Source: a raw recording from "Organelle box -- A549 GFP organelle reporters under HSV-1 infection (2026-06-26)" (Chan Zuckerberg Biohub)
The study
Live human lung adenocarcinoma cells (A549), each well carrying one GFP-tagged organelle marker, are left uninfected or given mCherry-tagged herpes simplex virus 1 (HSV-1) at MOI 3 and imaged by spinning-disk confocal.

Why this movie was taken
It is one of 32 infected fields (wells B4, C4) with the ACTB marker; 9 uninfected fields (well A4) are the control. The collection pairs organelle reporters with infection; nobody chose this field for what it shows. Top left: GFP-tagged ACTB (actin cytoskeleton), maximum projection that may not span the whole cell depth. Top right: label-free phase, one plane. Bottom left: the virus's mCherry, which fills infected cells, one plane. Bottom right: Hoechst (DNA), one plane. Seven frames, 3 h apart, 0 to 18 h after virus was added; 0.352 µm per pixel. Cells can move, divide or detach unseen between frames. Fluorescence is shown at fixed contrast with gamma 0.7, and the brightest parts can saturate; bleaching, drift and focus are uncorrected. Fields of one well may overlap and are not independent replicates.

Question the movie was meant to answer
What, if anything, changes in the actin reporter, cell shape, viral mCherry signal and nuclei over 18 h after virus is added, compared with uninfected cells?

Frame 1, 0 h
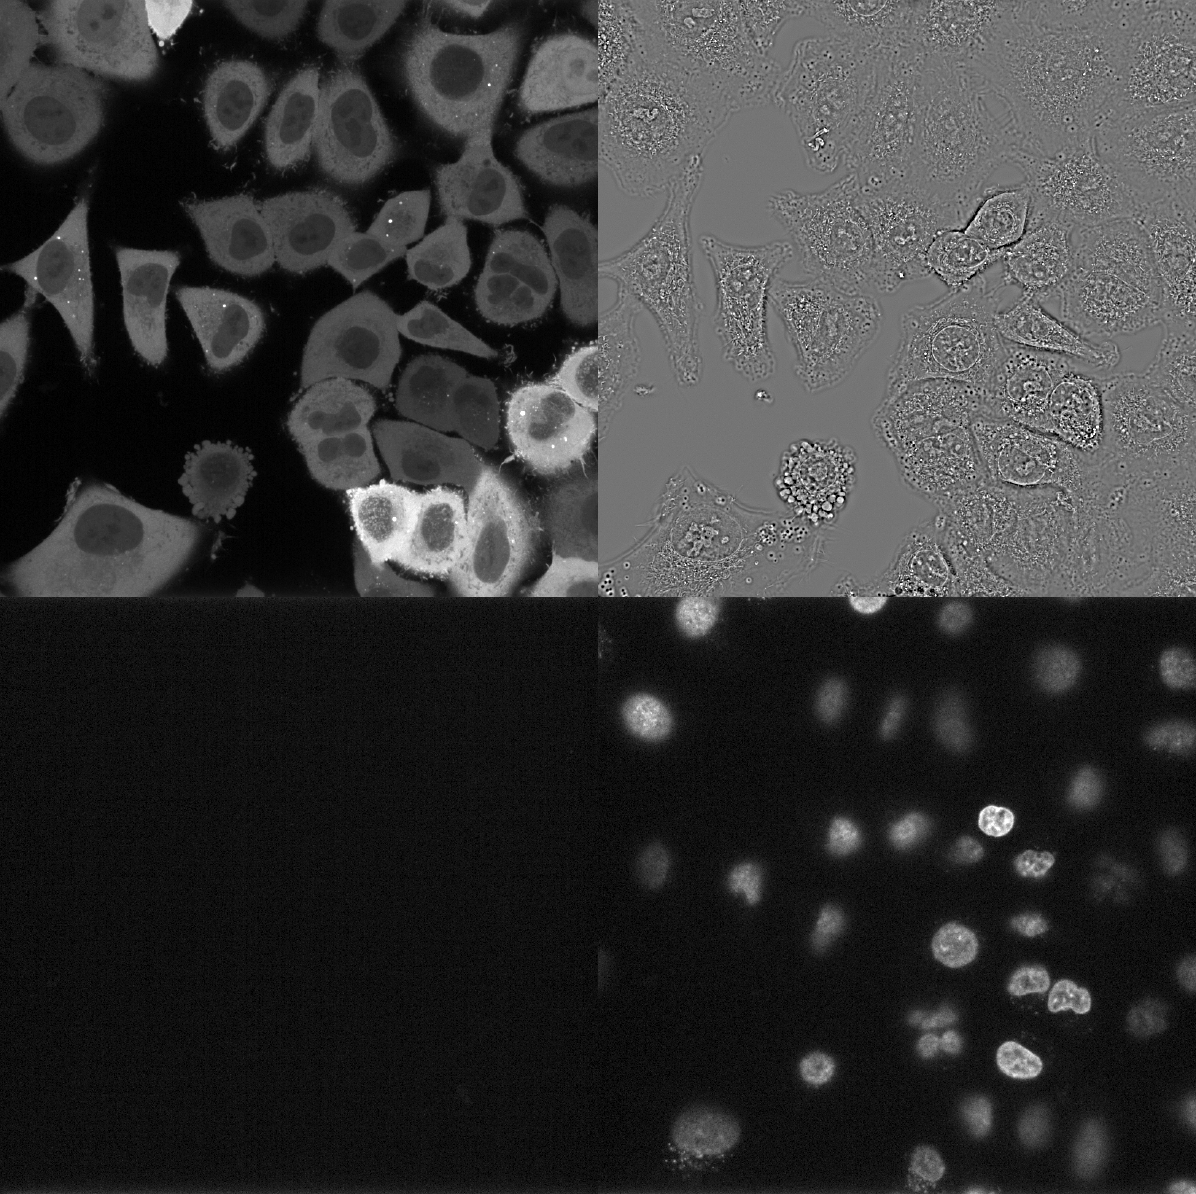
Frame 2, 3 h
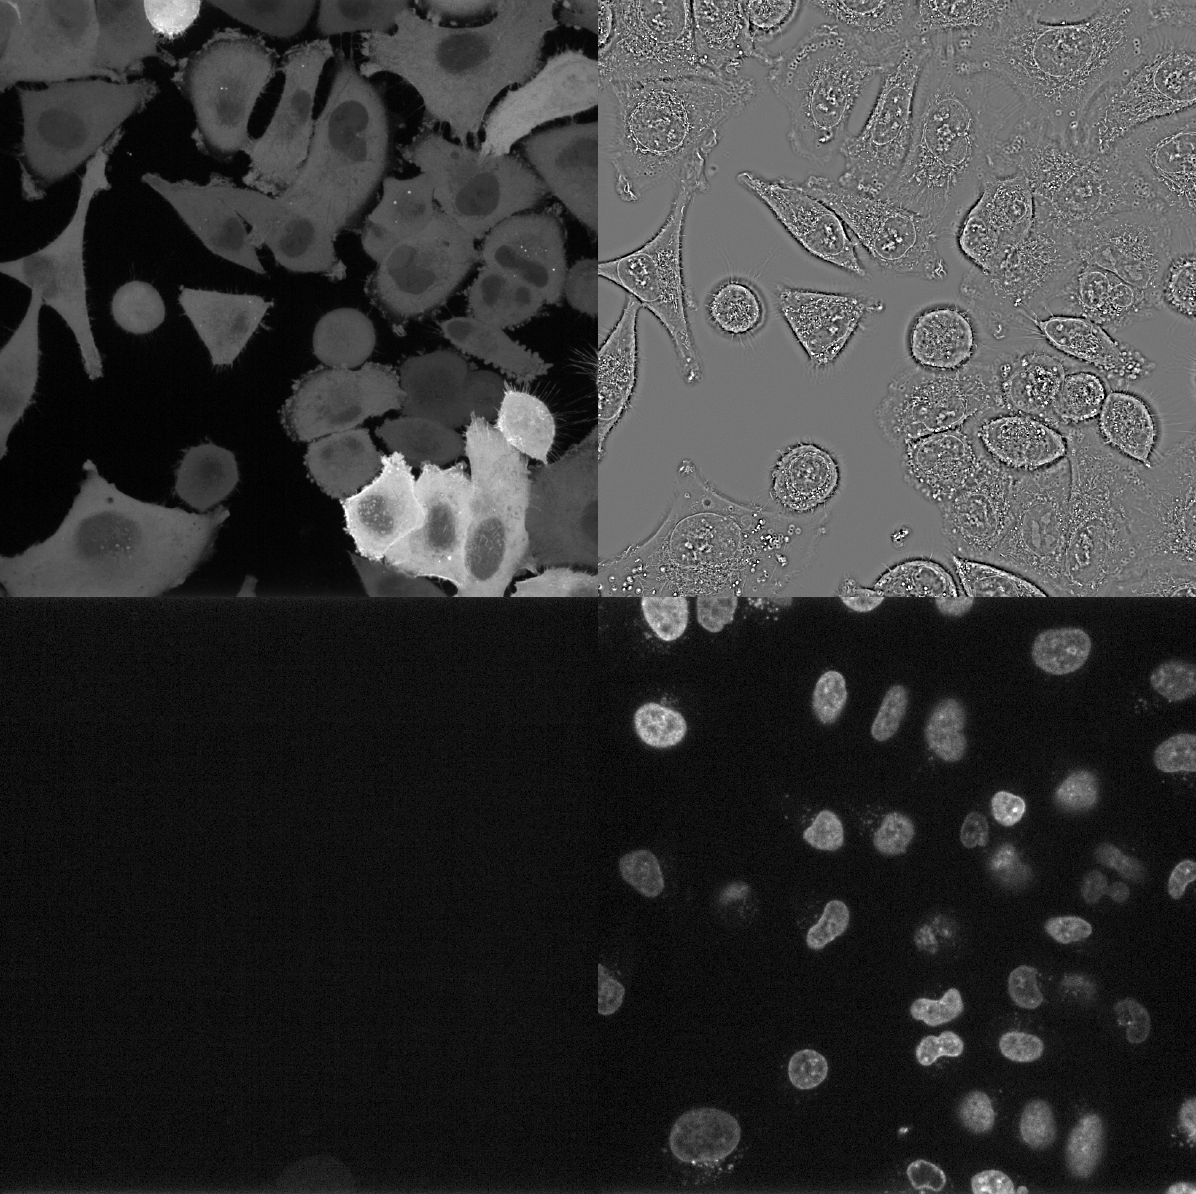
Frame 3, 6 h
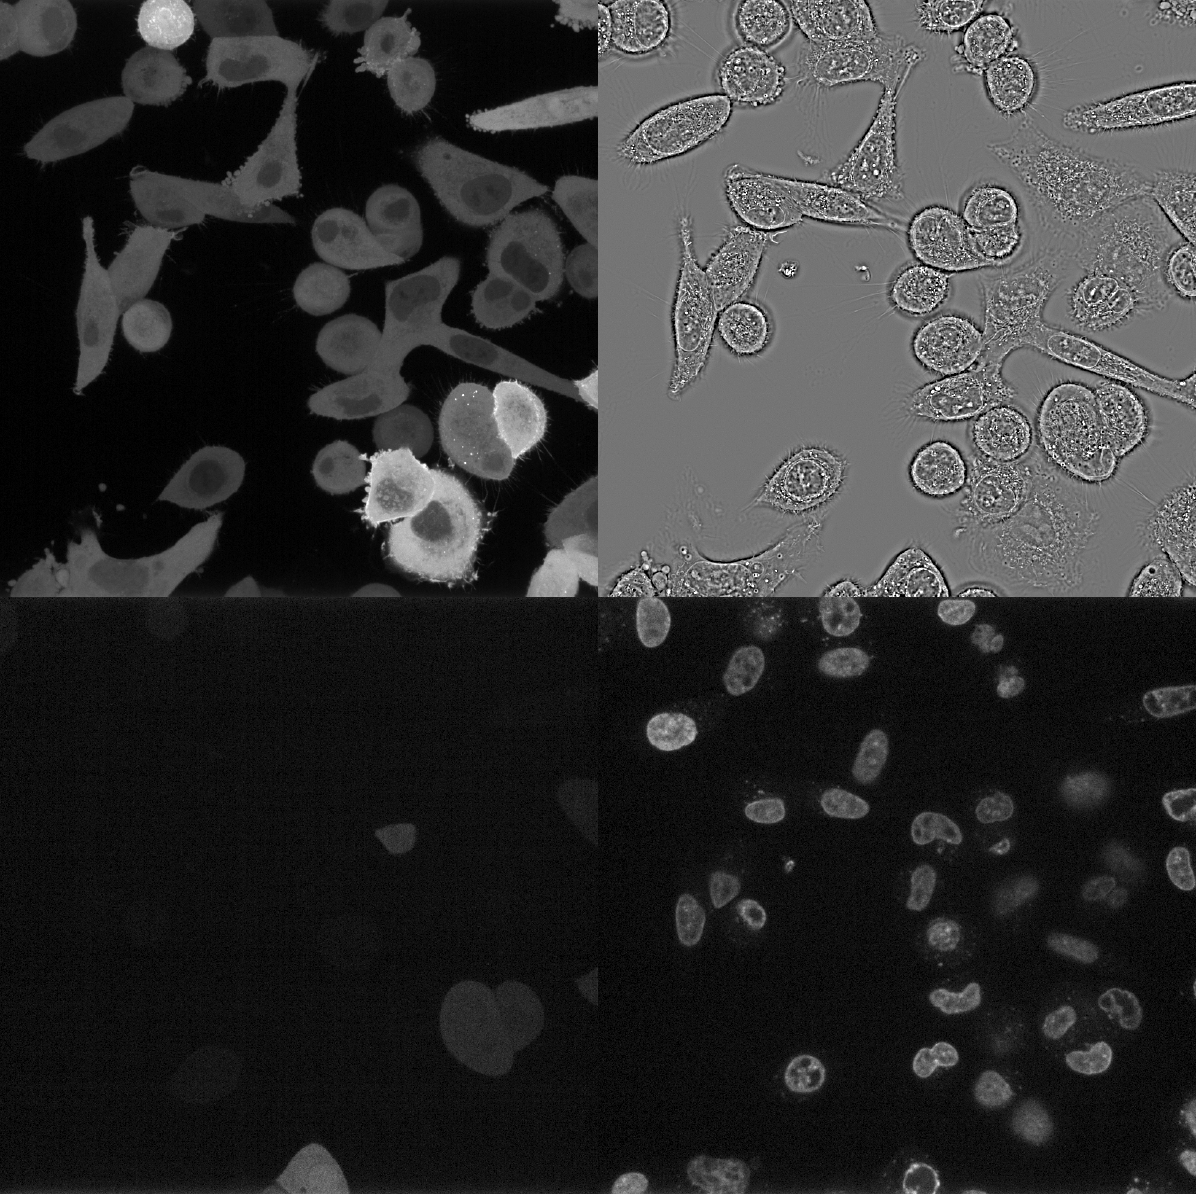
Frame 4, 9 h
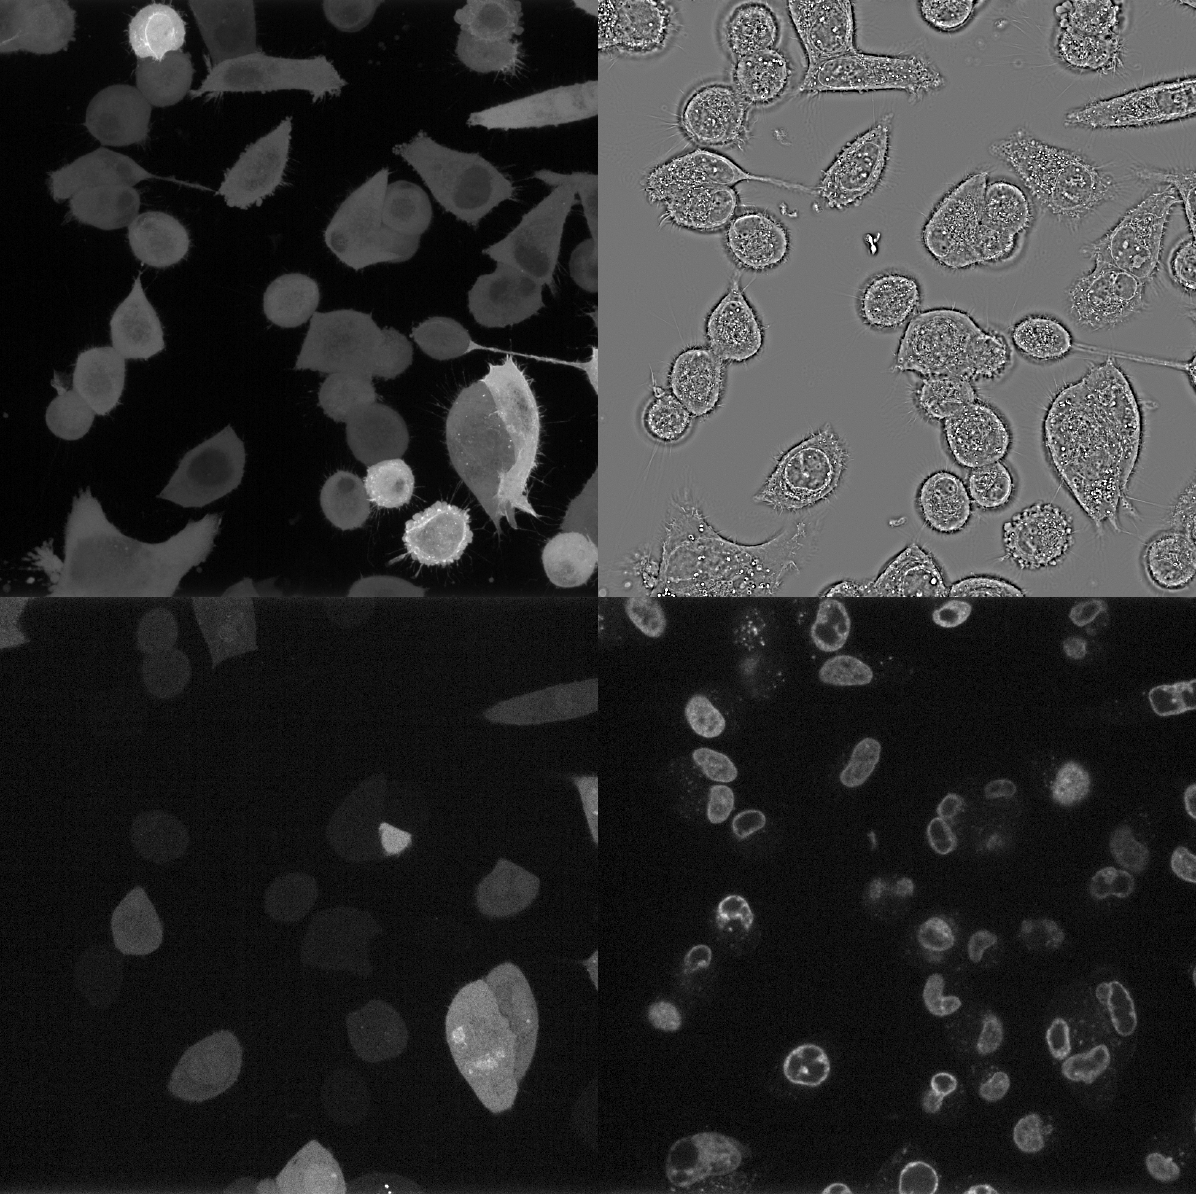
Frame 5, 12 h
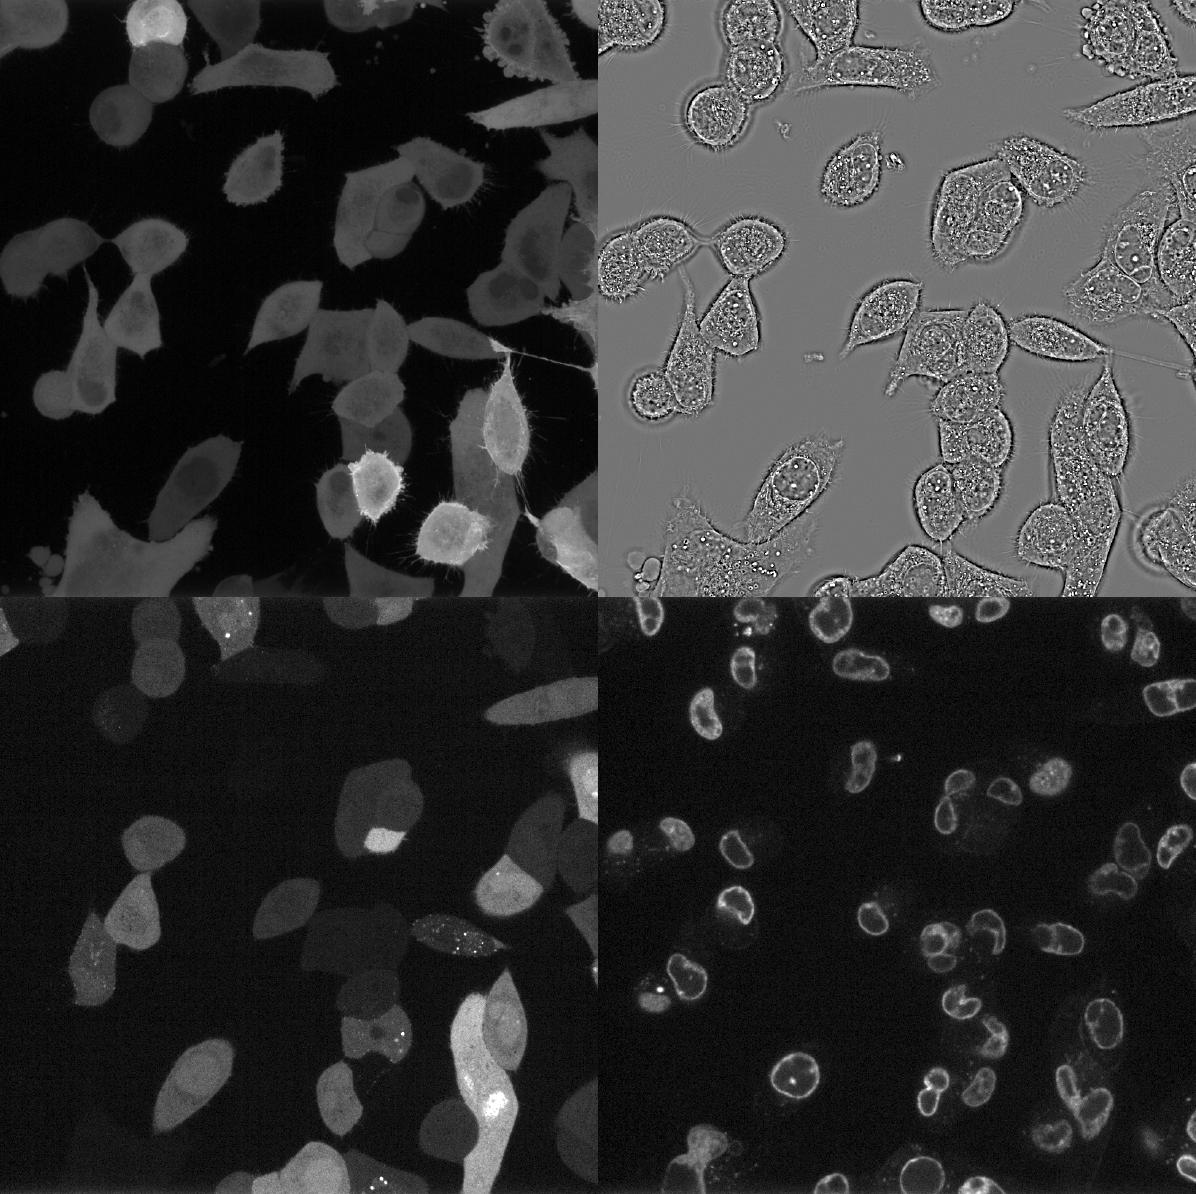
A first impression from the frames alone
Adhesion and shape collapse before detectable viral mCherry in many cells. Cells withdraw margins and round between 3 and 9 h, most of them before mCherry is visible. My earlier measurement has ACTB-GFP cover falling from about 66% to about 42% of the field between 3 and 6 h, whereas three uninfected fields gained cover. Most of these cells later express mCherry, so the collapse may be an entry or immediate-early effect, a soluble inoculum effect, or reporter lag. HSV-1 cytopathic rounding is well known. The less expected part is its near-synchrony set against an mCherry onset that is staggered over about 9 h, which suggests that the trigger for rounding is not the process that sets the reporter's timing.

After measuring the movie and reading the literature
Herpes-infected cells round up before their virus glow
Lung cells given herpes simplex virus pull in and round up between about 3 and 6 hours, some of them hours before the virus's red reporter can be seen in them, and rounded cells tend to turn red sooner than flat ones, which fits ordinary infection seen through a late reporter.

The tests that would settle the cause could not be run: this dataset has no mock inoculum, inactivated virus, inhibitor or immediate-early stain, and frames are 3 h apart.

What is seen is an early contraction. In the main field GFP cover holds at 0.63-0.67 to 3 h and falls to 0.42 at 6 h and 0.39 at 9 h, with nuclear counts kept. Phase shows drawn-in, refractile cells. All four infected fields opened contract; both uninfected fields spread.

The claim that most cells round before detectable mCherry is too strong. At 6 h in the main field only 4 of 13 round cells, but 6 of 9 spindle or retracted cells, are below the noise limit; many 'negative' cells are faintly red at gain 6. Over four fields 23 of 63 round cells are negative. At 3 h precedence is clearer: 5 of 7 (main) and 7 of 13 (C4_13) round cells are negative.

Does rounding go with infection? At 6 h, 40 of 63 round and 13 of 40 flat cells are mCherry-positive at the most sensitive cut (field-stratified p about 0.006), but the difference is marginal at cuts of 1.43 and 2 (p 0.065, 0.074) and absent for bright cells (14/63 versus 6/40, p 0.74). A better guide is what comes next: places with a round, mCherry-negative cell at 3 h were positive at 6 h in 12 of 14 cases, against 4 of 17 flat places, and 14 of 14 against 5 of 15 at 9 h. This follows positions in two fields, not identities, so moved cells and neighbours may contribute.

Near-synchrony holds in two B4 fields only (contraction spread 1.6-1.7 h, below frame spacing); C4 fields spread over 3.0-3.8 h, against 3.5-4.8 h for mCherry.

The best account is ordinary virus-caused rounding with a late, variable reporter. The conversion counts make a trigger unrelated to the reporter's timing less likely; flat bright cells and uneven delays in followed cells keep it open. A soluble or handling effect remains possible, as some cells blebbed at 0 h. The contraction is not made by maximum projection, thresholding or bleaching, because phase shows it. The dim association could be inflated by single-plane mCherry favouring thick cells, and by unblinded placement.

The nearest paper I opened, PMC5671993, shows mCherry onset spread over hours in Vero cells; rounding is classical HSV-1 damage (PMC10317221). What is left as new is only their order in these A549 fields.

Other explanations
1. Entry, tegument or immediate-early trigger with timing partly independent of the reporter: about 9% as the main account. For: bright flat cells, negative round cells, no association at high mCherry, contraction leading by about 1-5 h at half-maximum. Against: 12/14 versus 4/17 conversion.
2. Soluble inoculum, medium change or handling: about 6%. For: no mock inoculum is described, and some cells were already blebbing at 0 h in infected wells. Against: lasts to 18 h, staggered between cells, and round sites turn red earlier.
3. Signals from infected neighbours: about 2%; no spatial test was done.
4. Artefact: under 1% for contraction (four GFP thresholds, phase, kept nuclear counts). The association is less safe: single-plane mCherry may favour thick round cells, discs were placed unblinded, and site-based conversion can pick up neighbours or lose moved flat cells.

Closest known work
Nearest: PMC5671993 (opened in passages). Same: single-cell time-lapse of mCherry HSV-1, onset varying by more than 3 h at MOI 5, mostly 100-300 min. Differs: Vero cells, CMV-driven nuclear mCherry, no rounding times in passages read.
PMC6570482 (opened in passages): ICP4-YFP starts mostly at 1-4 h in fibroblasts at MOI 2, earlier than mCherry here; no rounding times in passages read.
PMC6249643 (opened in passages): label-free HSV-1-GFP in HeLa at MOI 10, cytopathic effect from 8-10 h, later than here; no per-cell order against reporter in passages read.
PMC10374626 (opened in passages): in fixed HeLa a subpopulation with higher viral gene expression is smaller and rounder at 12 h; no live order.
PMC10317221 (opened in passages): rounding is classical HSV-1 damage; with a VP22-null virus all cells are GFP-positive at 20 h without rounding, so they can separate in the opposite direction.
PMC10385634 (opened in passages): ICP4-linked Rap1b/CDC42/cofilin actin remodelling in corneal cells; possible route only.
PMC5850386 (opened in passages): review of alphaherpesvirus actin remodelling.
Left as new: only the order of rounding and dim mCherry in A549 cells of these fields.

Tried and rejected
Automatic watershed rounding class: merged clustered round cells; not used (which also stopped on an error after two fields). It gave no stable link of mCherry with area or circularity: in the main field at 6 h rho -0.30 and 0.10, p 0.14 and 0.62; C4_13 showed circularity rho 0.66 at 3 h and 0.40 at 6 h. Hoechst rim index: not used, because nuclear focus changes between frames. Unstratified round-versus-flat tests: replaced by field-stratified ones. GFP bleed-through: none in uninfected cells. Cell loss, saturation and bleaching: not supported. Searches on rounding order, cytoskeleton, adhesion and label-free imaging found no direct match in openly licensed titles and abstracts.

